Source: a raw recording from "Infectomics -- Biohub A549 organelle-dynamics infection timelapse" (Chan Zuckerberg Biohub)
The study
Live A549 human lung adenocarcinoma cells carrying fluorescent reporters are imaged in 3D over time by light-sheet fluorescence and label-free microscopy, with or without virus. With this marker the archive holds 30 Zika virus fields (MOI 5, five wells) and 6 uninfected control fields (one well).

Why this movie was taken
It is one of that collection, made to record organelle dynamics during infection; it was not chosen for what it shows and may be uneventful. Zika virus, MOI 5, well B4. Left panel: fluorescence, green = TOMM20 (mitochondria), magenta = pAL17 (viral infection reporter). The record does not describe pAL17's design; from general knowledge, such flavivirus sensors are anchored in the endoplasmic reticulum and move into the nucleus once cut by the viral protease. Right panel: label-free phase of the same field, one plane. 61 frames, 30 min apart, from 5 h to 35 h after infection (taking the archive's 'hours post perturbation' as the first frame); 0.227 µm per pixel. Fluorescence is a projection that may not span the cells' whole depth, shown with gamma 0.7 and fixed contrast; the brightest parts can saturate. Bleaching, drift and focus are uncorrected.

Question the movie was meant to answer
Do the mitochondria, the reporter's brightness and location, and the cells' shape and number change over these 30 h, and if so when and in which cells?

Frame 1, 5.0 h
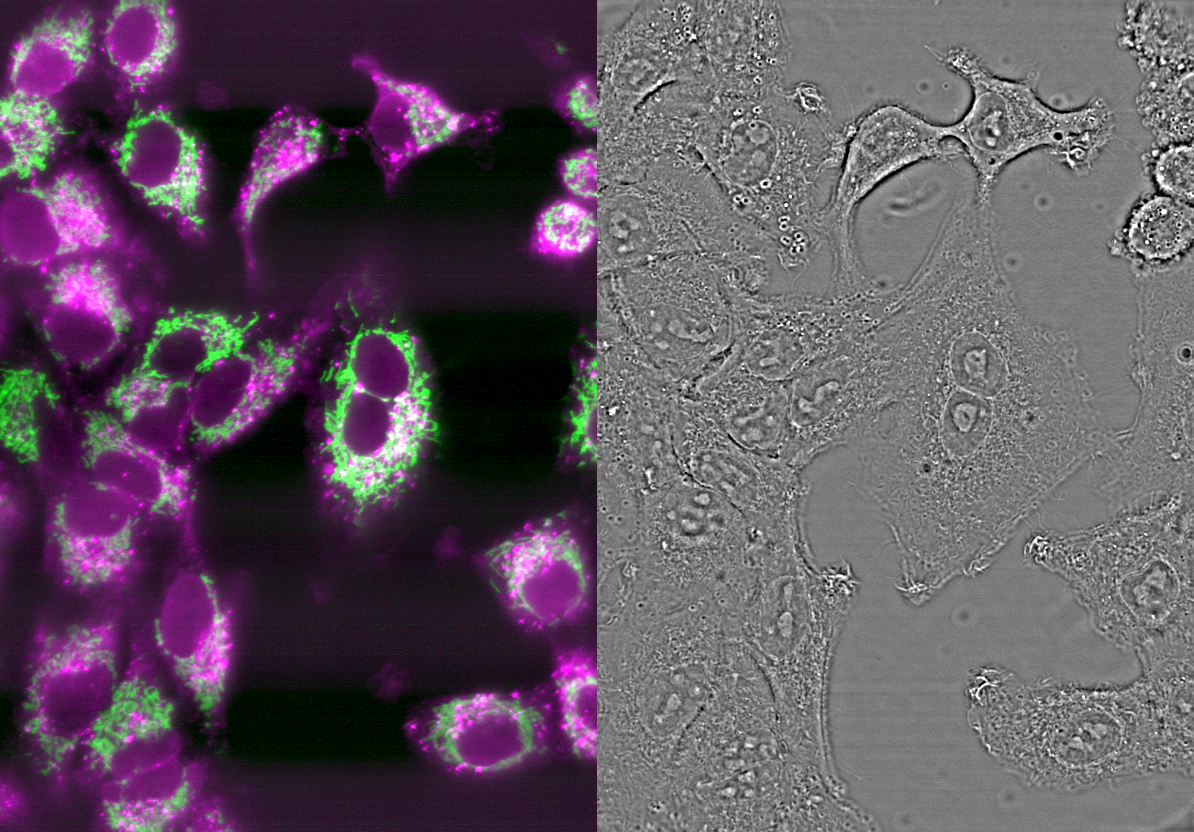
These A549 lung carcinoma cells are living hosts about five hours after Zika virus was added, probably early in its first replication cycle. Zika translates its polyprotein and copies its RNA on remodelled ER membranes. Mitochondria contact that ER, supply ATP and carry the MAVS antiviral signalling platform, so TOMM20, an outer-membrane import receptor, shows whether their network holds, fragments or collapses. pAL17 should report viral protease if, as in similar sensors, cleavage frees it from the ER to enter the nucleus (PMC9640912).

Most cells still look healthy: they lie flat, with distinct nucleoli, packed together on one side and spreading ruffled edges over open substrate on the other. Mitochondria crowd around nuclei, as threads in the large cell with two nuclei, which probably failed cytokinesis, and as shorter, denser pieces in several neighbours. Two slender, thicker cells stay joined by a thin bridge, and a few at the edge are round, either dividing, loosely attached or dying.

pAL17 already fills many nuclei evenly, but at only about half the level of the mitochondria-rich cytoplasm, which also holds bright puncta that could be vesicles or ER clumps. Uninfected wells show the same balance at this time, so the nuclear signal is baseline rather than cleavage. Infection must be judged by each cell's later rise in nuclear signal relative to its cytoplasm.

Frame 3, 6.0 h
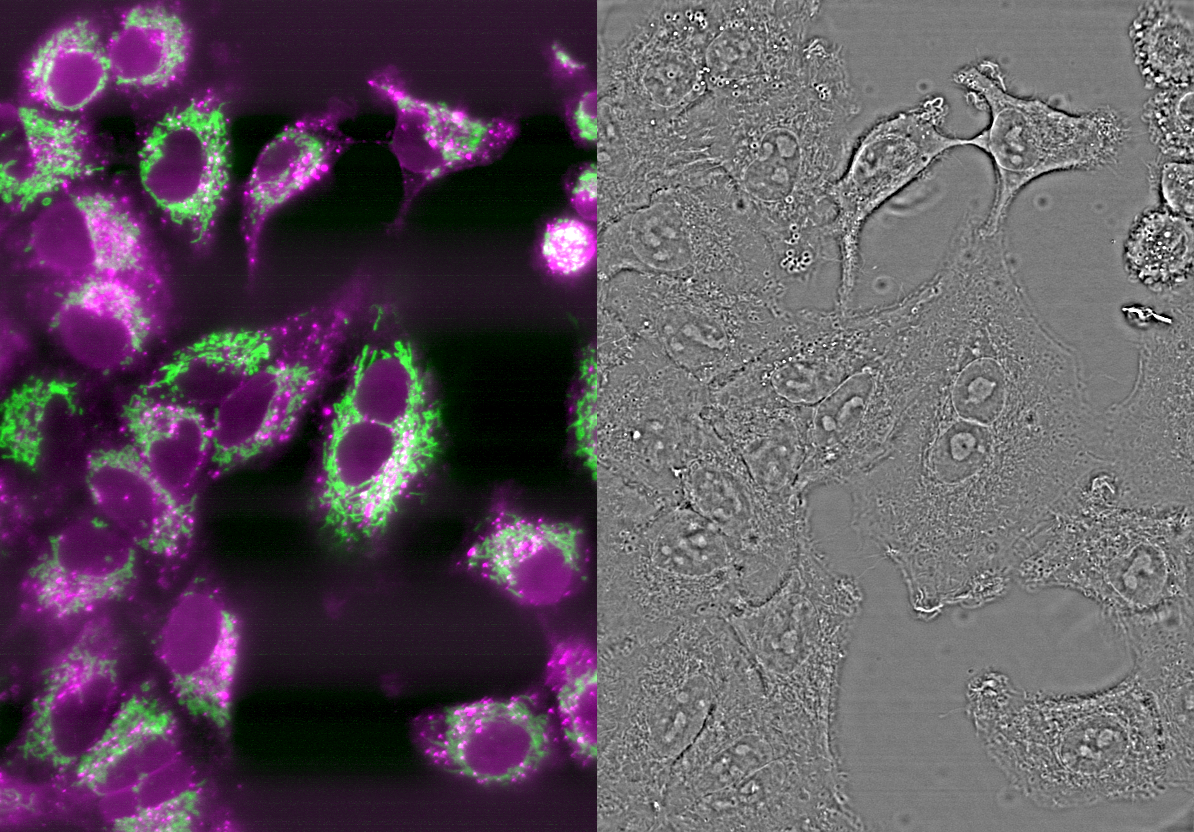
The cells are still behaving as motile, well-energised epithelial cells, with no visible sign yet that Zika has taken over. pAL17 stays at about its starting level in nuclei, with no cell showing a clear nuclear rise against its cytoplasm. That fits a baseline signal and an early stage when viral protease is probably scarce, though it cannot identify uninfected cells.

Mitochondria rearrange without collapsing. In the binucleate cell, TOMM20 threads draw out along the cell's long axis beside the nuclei, probably carried on microtubules as the cell changes shape; its lamella now meets the neighbour across the gap. A cell at the sheet's edge pulls in a tapering end and fans out a broad ruffled front, as actin-driven migration would produce.

The slender pair remains tethered, so they could be daughters with unfinished abscission or simply cells in contact. The round, rough-surfaced cell neither divides nor flattens, and its packed signals brighten; rounding concentrates label, so stress or death now looks somewhat likelier than mitosis.

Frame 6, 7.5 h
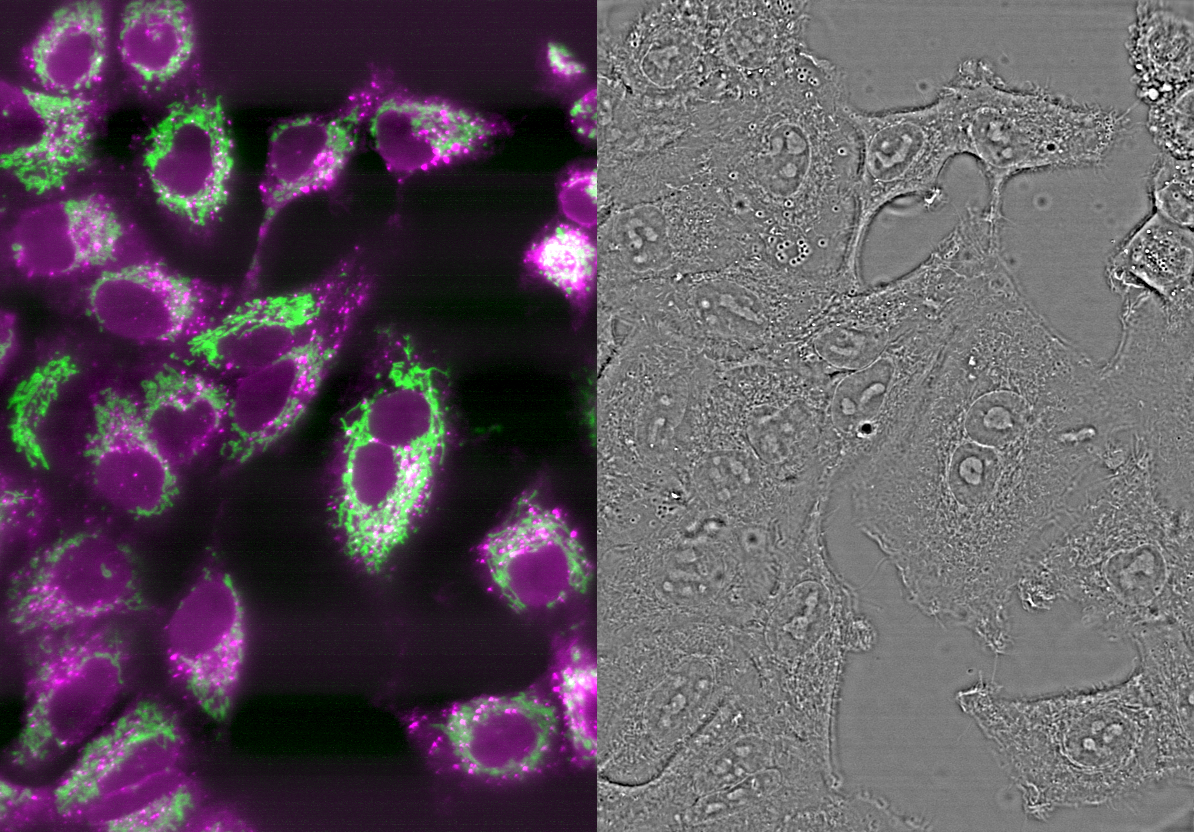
The cells are still adhering, crawling and reorganising their organelles, with no sign yet that Zika has disrupted them. The slender pair pull together: their thin bridge becomes a short neck, then a broad junction, and the left-hand cell flattens. Adhesion and actomyosin tension probably drive this; they could still be sisters, but abscission is not what the movie shows.

The round, rough-surfaced cell stays compact until 7.0 h, then becomes angular and sends a thin process toward the sheet. That weakens my earlier leaning toward death; it was more likely poorly attached or stressed and is starting to spread.

Mitochondria relocate rather than break up. TOMM20 narrows into a crescent beside one nucleus at the sheet's far side and packs into a tight bundle in a central cell, while the binucleate cell's threads gather toward its ends as its nuclei shift. Motor transport and nuclear movement could explain this without infection. Nuclear pAL17 shows no clear rise over cytoplasm, so protease activity remains undetected.

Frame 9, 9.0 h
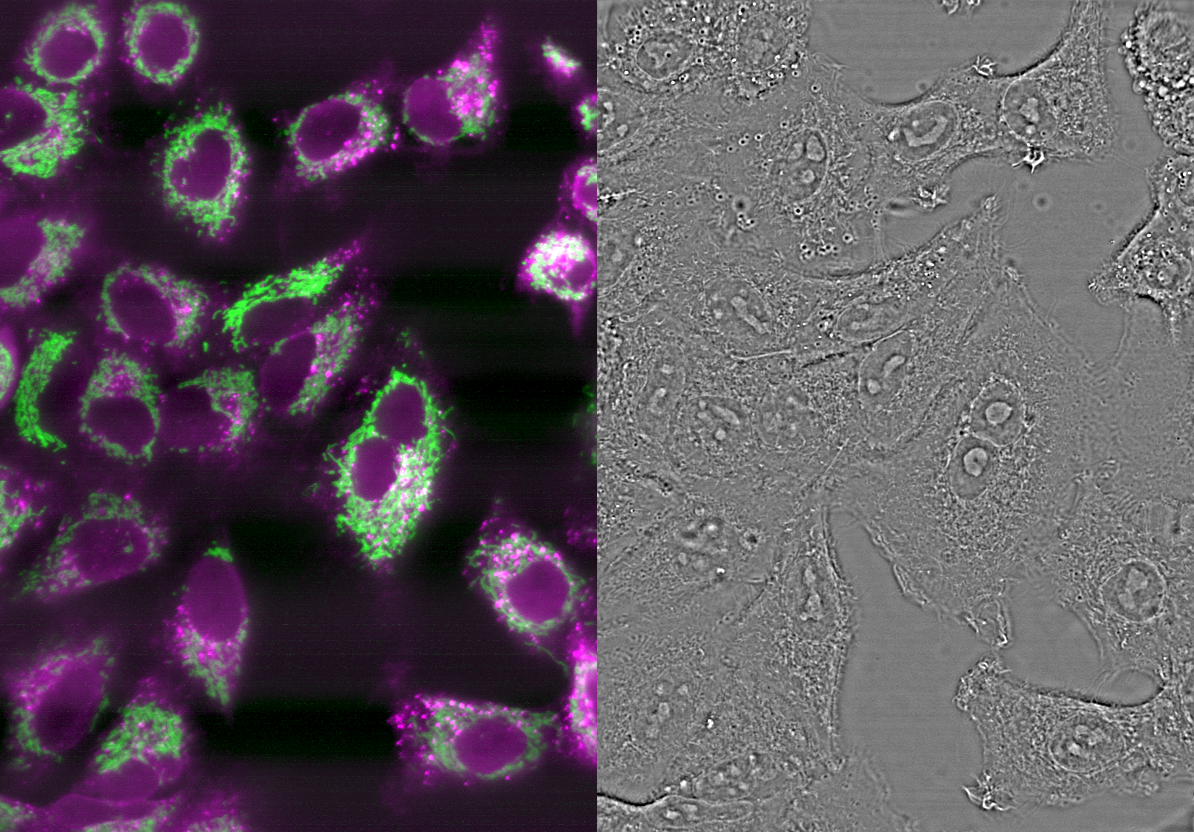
The host cells are still running normal migration and adhesion machinery, but one may be starting to respond to Zika. The paired cells let go of their long trailing attachments: both tails thin to threads by 8.5 h and are gone by 9.0 h, leaving the two cells broader and still joined. The right-hand cell meanwhile swings its leading process away from the tails, and its pAL17 puncta and mitochondria move into the new extension. Rear adhesions probably gave way under actomyosin tension while the microtubule tracks reoriented, carrying organelles with them.

The formerly round cell broadens, and its dense TOMM20 and pAL17 signals spread enough to resolve internal gaps, which supports recovery of adhesion over death.

Mitochondria remain filamentous in the flat cells. The crescent and tight bundle persist, while two adjacent sheet cells shift their mitochondria around turning or reshaping nuclei. In the right-hand cell of the pair, nuclear pAL17 rises by more than half between 7.0 and 9.0 h while the nucleus next to it stays flat. The nucleus is still dimmer than its cytoplasm and the cell is changing shape, so this is only a hint of protease activity, but the timing fits a dengue virus sensor of this kind, which began to move at about 8 h (PMC9640912). Some sheet nuclei look slightly dimmer, which bleaching, dilution or focus could explain.

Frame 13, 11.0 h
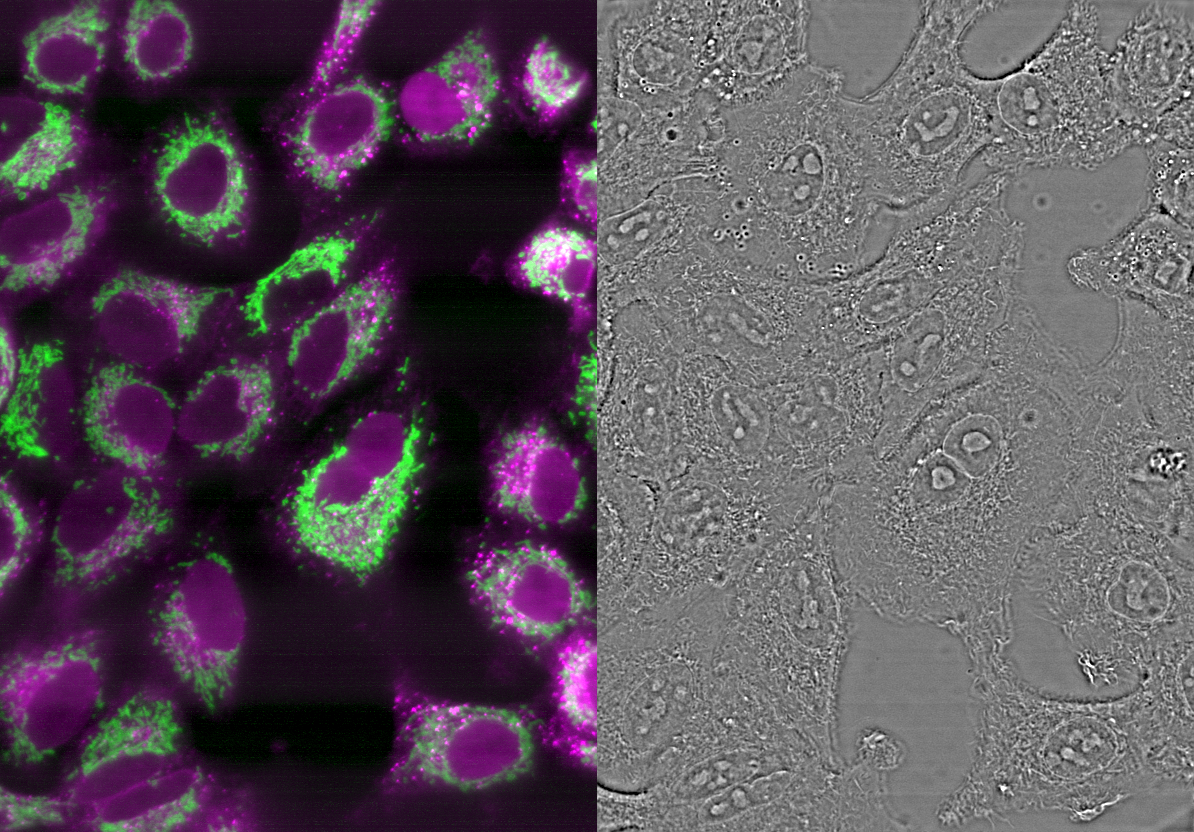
One cell now gives the first plausible sign of Zika protease activity. In the right-hand cell of the former slender pair, nuclear pAL17 nearly doubles between 9.0 and 11.0 h and overtakes its own cytoplasm, while the cytoplasmic signal weakens. That opposite change fits cleaved reporter leaving the ER for the nucleus, and nuclei clearly brighter than their cytoplasm are almost absent from uninfected wells. The cell is also reshaping, so thickness or focus could contribute to its brightness. Its TOMM20 network stays spread beside the nucleus, so any early infection has not visibly collapsed it. No other nucleus rises as far, but the pair's left cell starts to brighten, and the binucleate cell's cytoplasmic pAL17 drops by nearly half while its nuclei hold their level.

Elsewhere, ordinary motility continues. The binucleate cell spreads toward its lower neighbour and meets it, its nuclei rotate, and its mitochondria leave the nuclei's upper pole to form a cup below, probably as nuclei and microtubule tracks reposition together. The crescent at the sheet's far side broadens and loosens but still hugs one face of its nucleus. A process bearing mitochondria and pAL17 puncta enters from beyond the field and reaches the pair's left cell.

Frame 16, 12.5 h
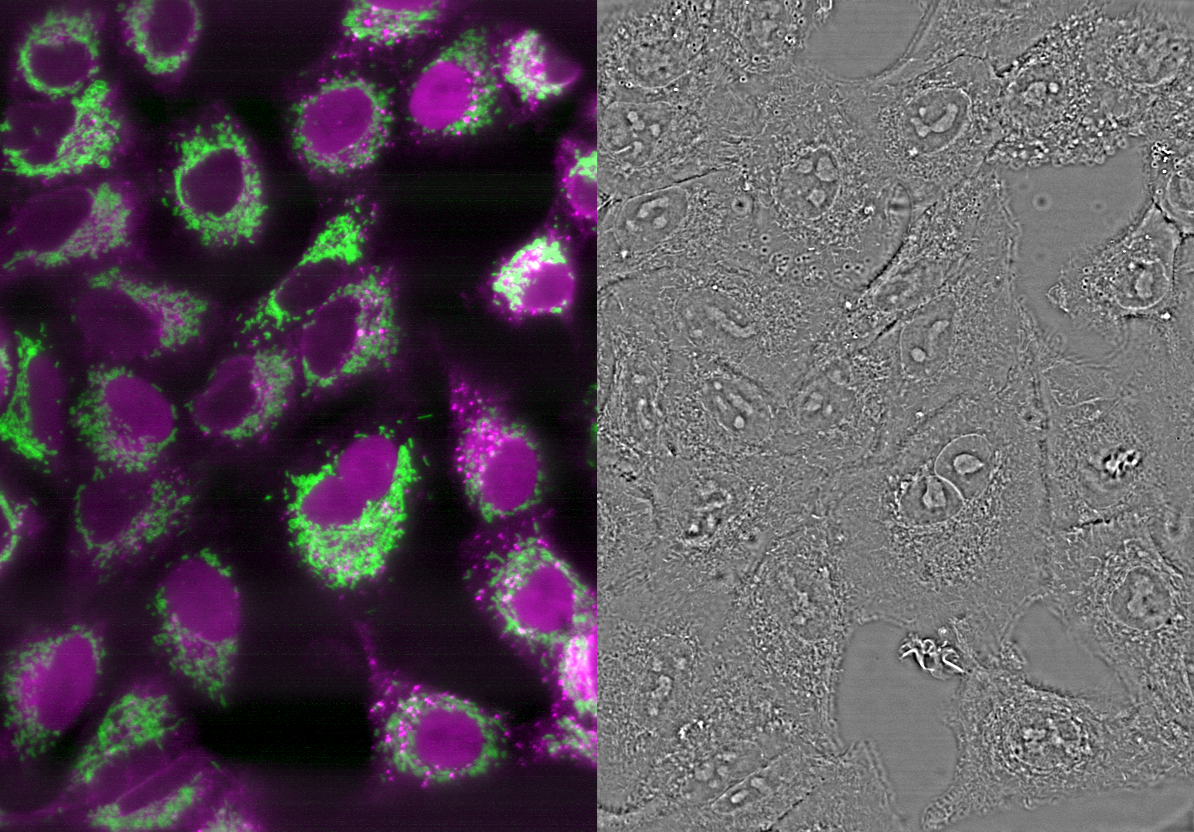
Zika protease activity now looks likely in the first candidate and is beginning in others. The right-hand cell of the pair keeps its high nuclear pAL17 through 12.5 h, so the rise was not a one-frame fluctuation; a few bright puncta remain, but the rest of its cytoplasm stays dimmer than its nucleus. The pair's left cell follows: its nucleus is more than twice as bright at 12.0 h as at 9.0 h, while its cytoplasm fades. The binucleate cell shows the same opposite change more gently, its two nuclei brightening as the puncta around them thin out. In uninfected wells both compartments dim together, so bleaching cannot explain this. TOMM20 networks do not collapse in any of the three.

The narrow cell with crescent-shaped mitochondria shows the clearest organelle change: its crescent wraps the nucleus at 11.5 h, then parts by 12.0 h into clusters at both ends of the nucleus. Its nucleus stays dark in the reporter and the cell is squeezed between neighbours, so elongation and microtubule transport probably explain this better than infection.

Migration continues. The cell whose process had entered brings its mitochondria into view and helps close a gap, while the thick cell beside the open space flattens enough to reveal its nucleus. Another cell extends a process at 12.5 h, with pAL17 puncta moving into it ahead of most mitochondria.

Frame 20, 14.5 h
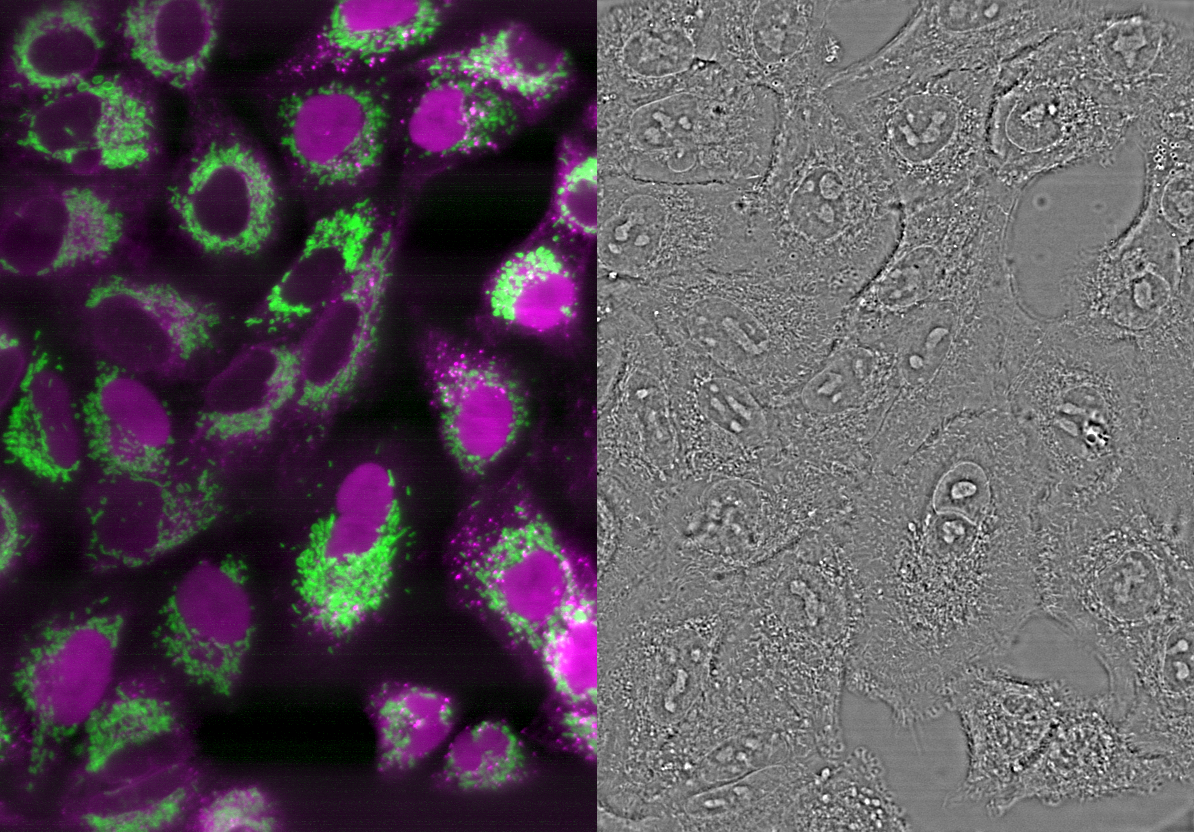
The cell cycle still runs in this Zika-exposed culture. The lower cell beside the gap withdraws its process, rounds onto retraction fibres at 13.5 h, becomes two cells by 14.0 h and re-spreads by 14.5 h. At 13.5 h pAL17 loses its nuclear compartment and surrounds a dark centre, probably the chromosomes; both daughters then regain nuclear signal. Envelope breakdown and renewed import explain this without new cleavage, so division resets the readout. TOMM20-labelled mitochondria are shared between both daughters.

Protease activity now looks likely in several cells. In the cell on the binucleate cell's upper right, nuclear pAL17 climbs steadily while its puncta weaken; the compact cell beside the upper gap shows a similar nuclear rise and less signal over its mitochondria. The binucleate cell has joined them: its nuclei are modestly brighter than at 10 h, and with its cytoplasm largely cleared they are now about twice as bright as it is. The neighbouring flat cells keep dark nuclei, which argues against a field-wide brightness shift, though thickness and overlap of the two nuclei could add to the rise. The earlier candidate stays bright.

The binucleate cell's nuclei align end to end, pushing out of their still-intact mitochondrial cup.

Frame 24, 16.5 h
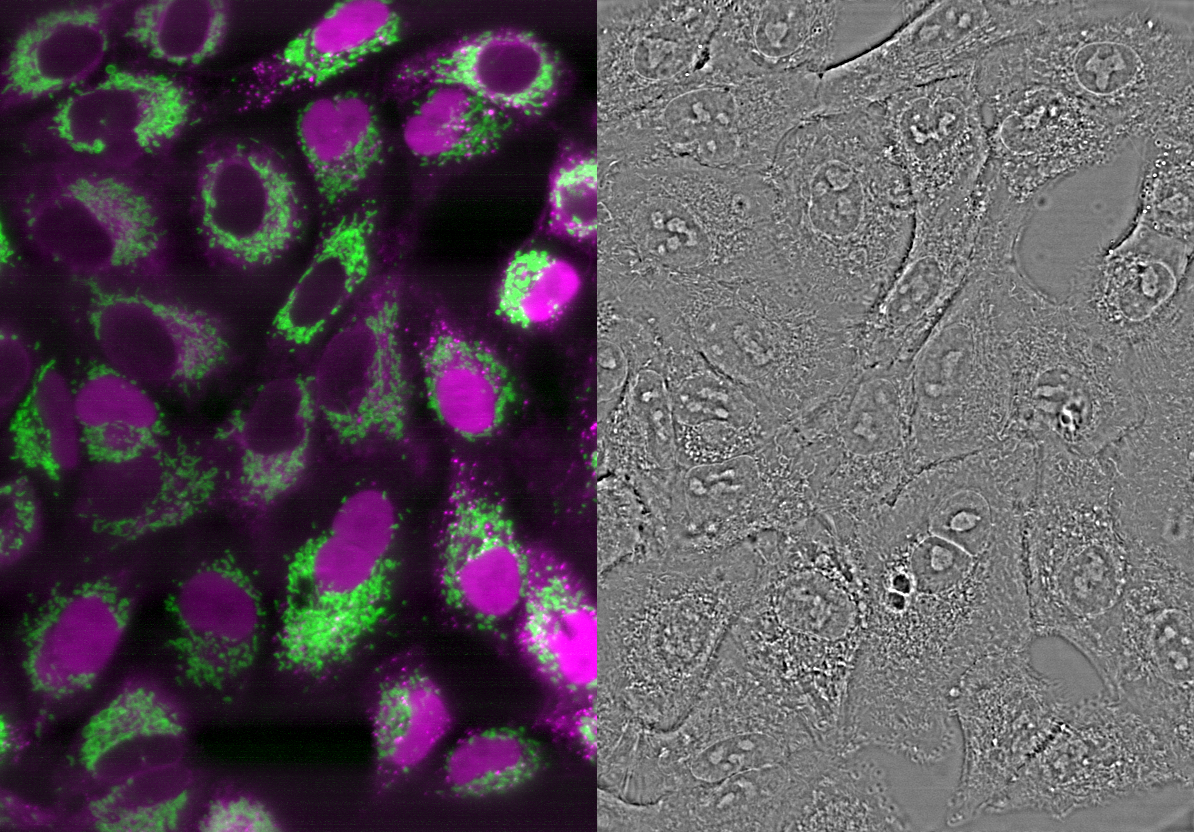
Zika protease activity is now likely in a large minority of cells, about a third of the nuclei in view, though not throughout the culture. In the candidate above and to the right of the binucleate cell, pAL17 keeps brightening in the nucleus while most of the cytoplasmic puncta disappear, leaving the nucleus about three times brighter than its cytoplasm. The puncta-rich neighbour below it now follows, as the cell narrows. The compact cell beside the upper gap also gains nuclear signal. The binucleate cell's nuclei level off but stay about twice as bright as its emptied cytoplasm, so it belongs with the activated cells despite its modest brightness. Many sheet nuclei stay darker than their cytoplasm, so cell-specific cleavage explains this better than a field-wide shift.

Mitochondria survive in all of these cells. In the compact cell TOMM20 marks short, rounded pieces, but a thick cell could also give that look. By 16.5 h the binucleate cell has refractile bodies beside its lower nucleus, with a gap in the mitochondria there; vacuoles or engulfed debris are possible.

Both daughters enlarge, and their refilled nuclei now exceed their cytoplasm by about half. Import after mitosis alone does not produce that in uninfected wells, so cleavage is probably under way in them too. Neighbours narrow the lower gap.

